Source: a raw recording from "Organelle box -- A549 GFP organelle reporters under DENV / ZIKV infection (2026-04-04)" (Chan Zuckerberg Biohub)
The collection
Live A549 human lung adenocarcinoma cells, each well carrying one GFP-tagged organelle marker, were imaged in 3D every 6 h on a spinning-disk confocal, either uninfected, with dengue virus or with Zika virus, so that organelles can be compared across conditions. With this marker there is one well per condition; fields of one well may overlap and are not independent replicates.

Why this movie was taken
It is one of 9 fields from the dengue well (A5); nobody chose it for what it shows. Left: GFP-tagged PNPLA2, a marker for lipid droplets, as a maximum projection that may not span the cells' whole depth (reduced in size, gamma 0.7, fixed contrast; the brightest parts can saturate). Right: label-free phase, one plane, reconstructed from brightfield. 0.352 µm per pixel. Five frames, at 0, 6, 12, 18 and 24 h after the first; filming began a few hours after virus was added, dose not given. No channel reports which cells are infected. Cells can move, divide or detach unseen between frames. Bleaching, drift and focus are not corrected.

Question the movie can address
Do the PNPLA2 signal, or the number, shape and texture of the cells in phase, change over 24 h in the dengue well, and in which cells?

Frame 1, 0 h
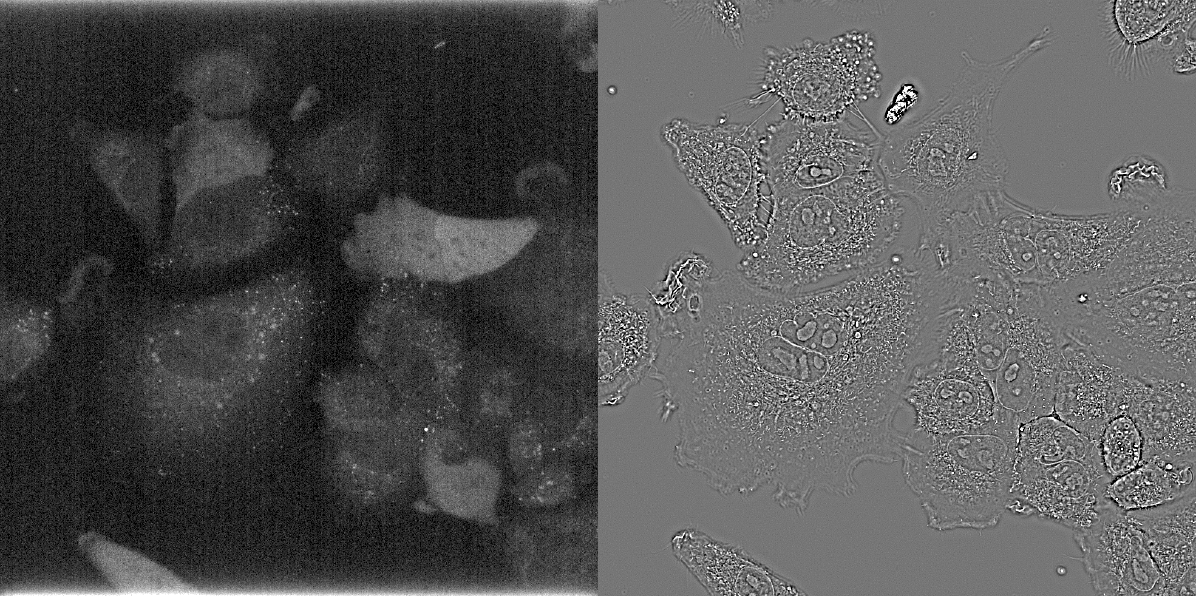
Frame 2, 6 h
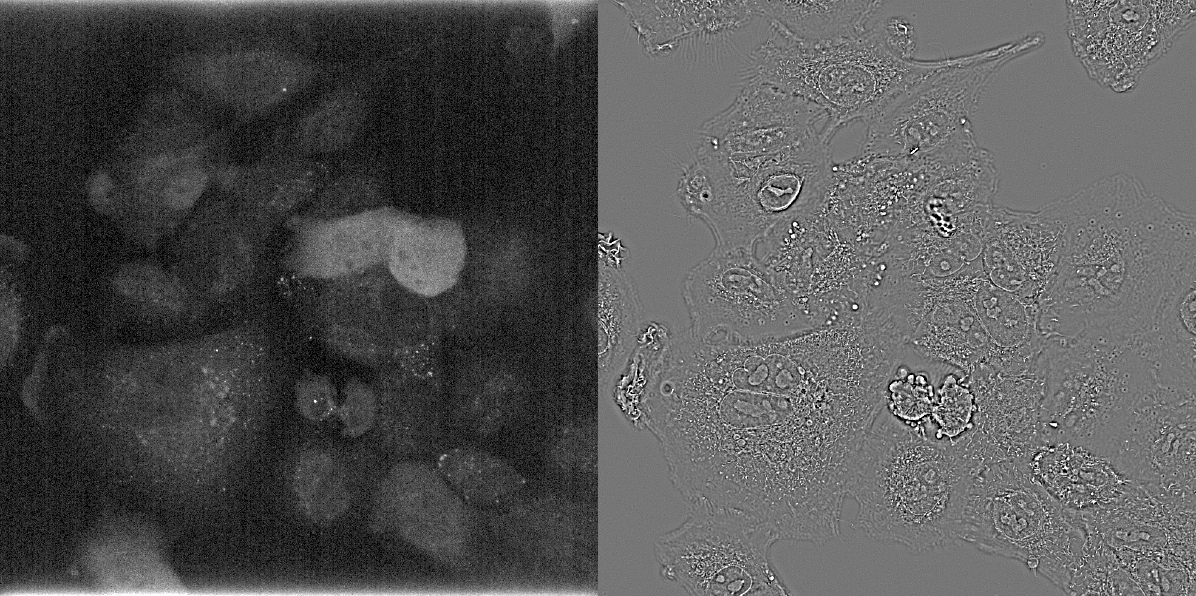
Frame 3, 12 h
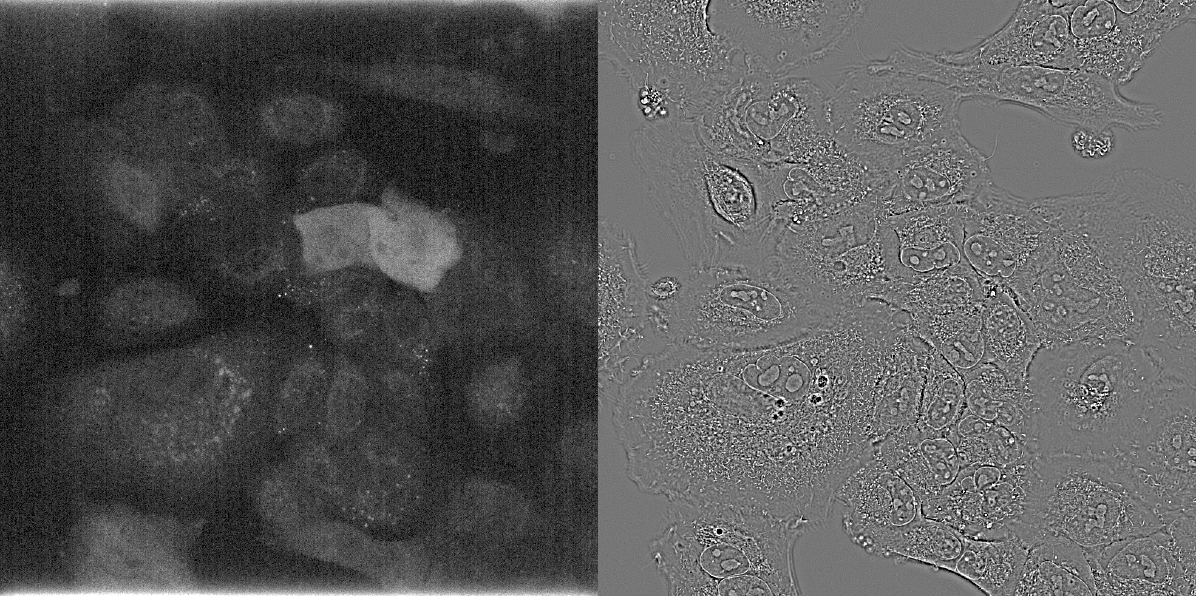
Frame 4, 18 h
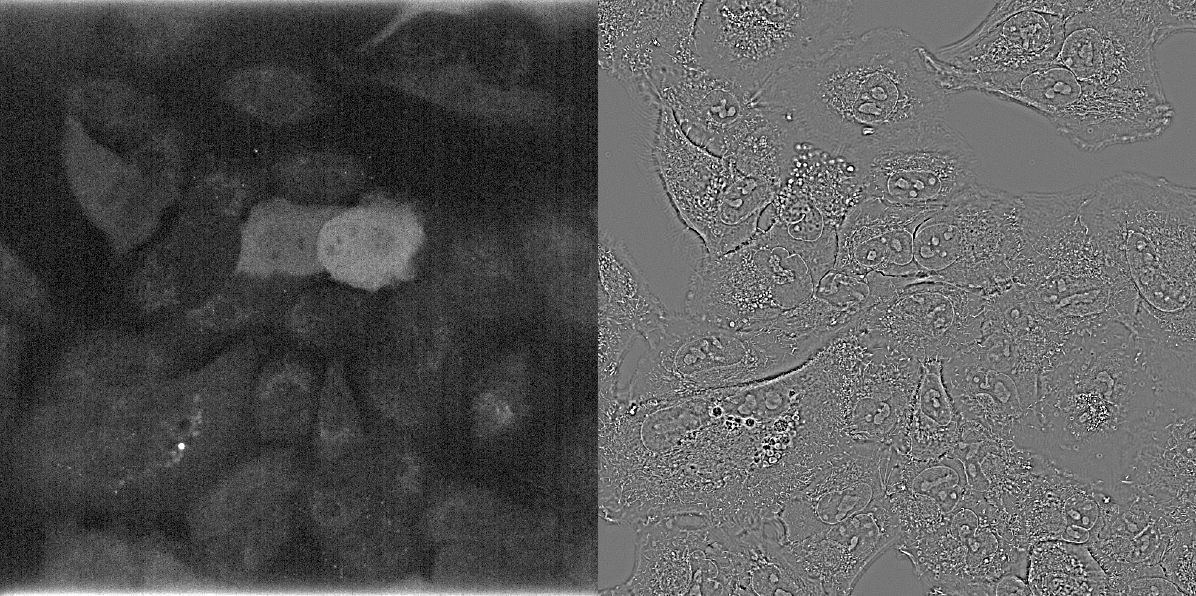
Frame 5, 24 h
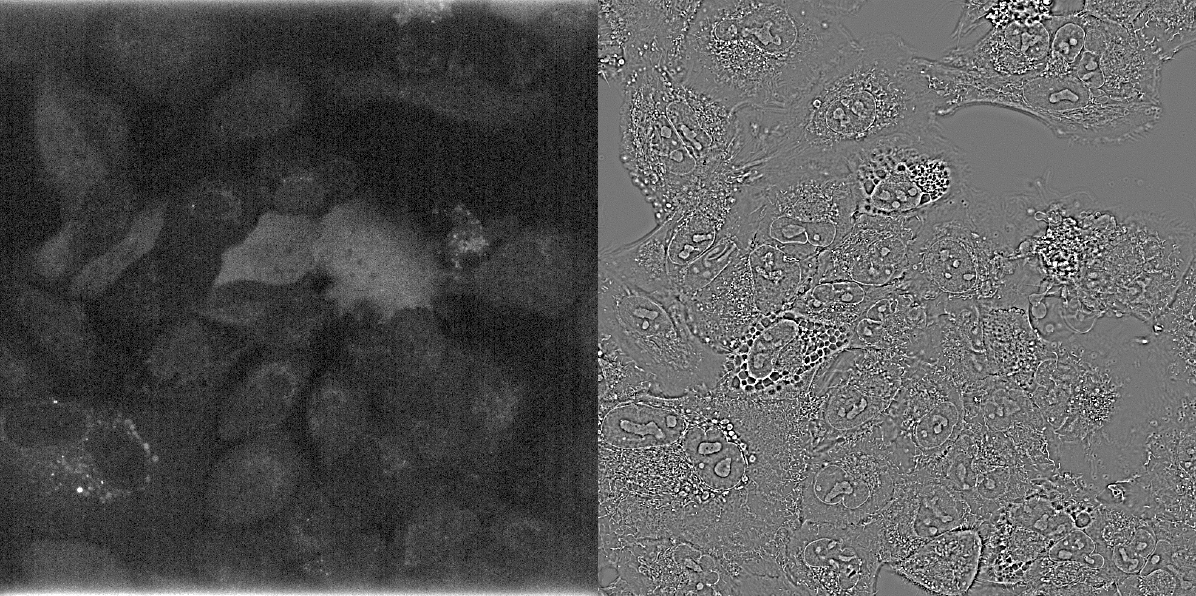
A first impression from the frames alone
Abrupt foam-like vacuolation of single cells within one 6 h interval, with little PNPLA2 on the vacuoles. Seen: at 24 h at least three cells are packed with dark-cored, thin-walled bodies around intact-looking nuclei. The cell in the same place above the strongest pair looked ordinary at 18 h. Neighbours in contact with these cells stay normal. PNPLA2 does not outline the vacuoles. Known: some flaviviruses and endolysosomal stress can vacuolate cells from ER or endosomes. Inference: an all-or-none, cell-autonomous switch fits late-stage infection in individual cells better than a medium effect, but infection is not marked. A paraptosis-like ER dilation, macropinocytosis or PIKfyve-type endolysosome swelling would look similar.

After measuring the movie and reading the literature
Single cells turn foamy late in dengue well
By 24 hours, eight cells in three fields of one dengue-treated well held many clear, foam-like bubbles that do not look like lipid droplets, and two of them were ordinary six hours earlier; none were seen in two uninfected fields.

First, what cannot be settled: no viral antigen, ER or endosome marker, replicate well or blinded score is available, so cause and membrane identity are untested.

A549 cells carrying a lipid-droplet reporter were filmed for 24 h in a dengue well. The first reader saw single cells turn abruptly foamy between the last two frames, without the reporter on the bubbles, and suggested late infection.

The foam is real. At 24 h three cells hold packed vacuoles about 2 µm across (up to 4 µm), dark inside with bright walls, around nuclei that still look intact. Abruptness is proven for one of the three: the cell above the bright pair, recognised by four nucleoli, is ordinary at 12 and 18 h and foamy at 24 h. One cell in another dengue field does the same. The other two named cells could not be followed securely. The effect is graded, not all-or-none: some cells are sparsely vacuolated, and the giant cell had a few vacuoles from 12 h.

The vacuoles are unlikely to be lipid droplets. PNPLA2 spots sit on positive phase in all six movies, opposite to the vacuoles, and GFP is lower inside vacuoles than in their walls beyond a shift null in five of seven cells, within it in two. GFP is a maximum projection and phase a single plane, so faint GFP on walls could be hidden; the projection cannot create the foam, which is seen in phase. Defocus can invert contrast, but sharp walls and nuclei argue against it.

By eye, 8 cells in three dengue movies and 3 in one Zika movie were vacuolated at 24 h, and none in two uninfected movies. An automatic index jumps at 24 h in two of three dengue movies (16.6 and 18.2%; uninfected never above 8.1%). Against this, DENV_4 (8.6%) and Zika (8.4%) are not separated at 24 h, and DENV_4's 18 h peak is debris.

The best reading is late virus-associated vacuolation of the paraptosis-like kind, described for Zika. The nearest opened dengue paper shows vacuolated glioblastoma cells with enlarged ER by EM (PMC10476378). What remains new is the before/after in two living A549 cells. Macropinosome swelling looks similar and a drug can induce it in A549; a bystander response is possible, as in dengue-exposed blood. The record has no paper and does not mention this.

The collection's NCLN (ER) and LAMP1 wells offer the next test: which marker lines the vacuoles at 24 h, scored blind against uninfected wells.

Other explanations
(1) Endolysosomal or macropinocytic swelling, with or without infection: about 35% for the vacuoles' origin. For: A549 cells make phase-visible macropinosome vacuoles under a drug (PMC9267113); the giant cell has isolated round vacuoles from 12 h. Morphology alone cannot separate it from ER. (2) Lipid droplets: about 4%. Against: PNPLA2 puncta have positive phase in all six movies (+4.9 to +6.9 versus +0.2 to +0.9 twelve pixels away), vacuoles are dark (-26 to -42, though dark by selection) and GFP-poor in five of seven cells. Some droplets may lack PNPLA2; no lipid dye. (3) Well, medium or bystander effect not needing infection of that cell: about 30%. For: single wells, near-synchronous onset. Against: the denser uninfected_1 shows none and neighbours in the same medium look ordinary. (4) Imaging or reconstruction artefact: about 3%. Contrast can invert out of focus, and out-of-focus debris did fool the detector; but in A, B and D0-left walls and nuclei are sharp in the same plane beside ordinary cells.

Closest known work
Nearest opened: PMC10476378 (passages): dengue-3 in U251 glioblastoma; EM shows vacuolated cells and hypertrophic ER, read there as apoptosis. Same: vacuolation in a dengue-infected human cell line. Differs: fixed cells, other line and serotype. Left as new: the before/after of 2 living A549 cells within 6 h.
PMC6971992 (passages): review; Zika makes extensive ER-derived vacuoles ending in paraptosis-like death; no such statement for dengue in the passages read.
PMC7508361 (passages): Zika, human myoblasts, vacuolization at 48 h.
PMC8121593 (passages): dengue in whole blood; vacuolated mononuclear cells 82.5% versus 24.1% mock at 24 h, tied to TNF-alpha; supports a bystander rival.
PMC9267113 (passages): drug-induced macropinosome vacuoles in A549, no virus.
PMC5478702 (passages): vacuoles in Zika-infected mouse Sertoli cells.
PMC9555206, PMC7697661 (abstract openings only): Zika vacuoles in human neural progenitors.
PMC5470047 (Monel 2017; could not be opened): Zika, massive vacuolization and paraptosis-like death; whether it tested dengue or A549 was not checked.

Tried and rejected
Phase-correlation registration gave meaningless shifts, so cells were matched by nucleoli. The first vacuole detector did not separate foam from granules; a large-object version was specific but insensitive (>=28 px counts 18 to 24 h DENV_8 25 to 46, DENV_0 23 to 61, DENV_4 32 to 33, ZIKV_8 25 to 39, uninfected_1 20 to 31, uninfected_8 19 to 15); one of its two DENV_0 clusters (near x 64, y 445) is out-of-focus debris, shown by a check. The first GFP test returned NaN from an empty ring and was redone. A check and 13 crops have a 2 px phase offset (panel starts at column 598). No proportion test: one well per condition, cell totals not segmented, fields may overlap. Blind scoring was not done.

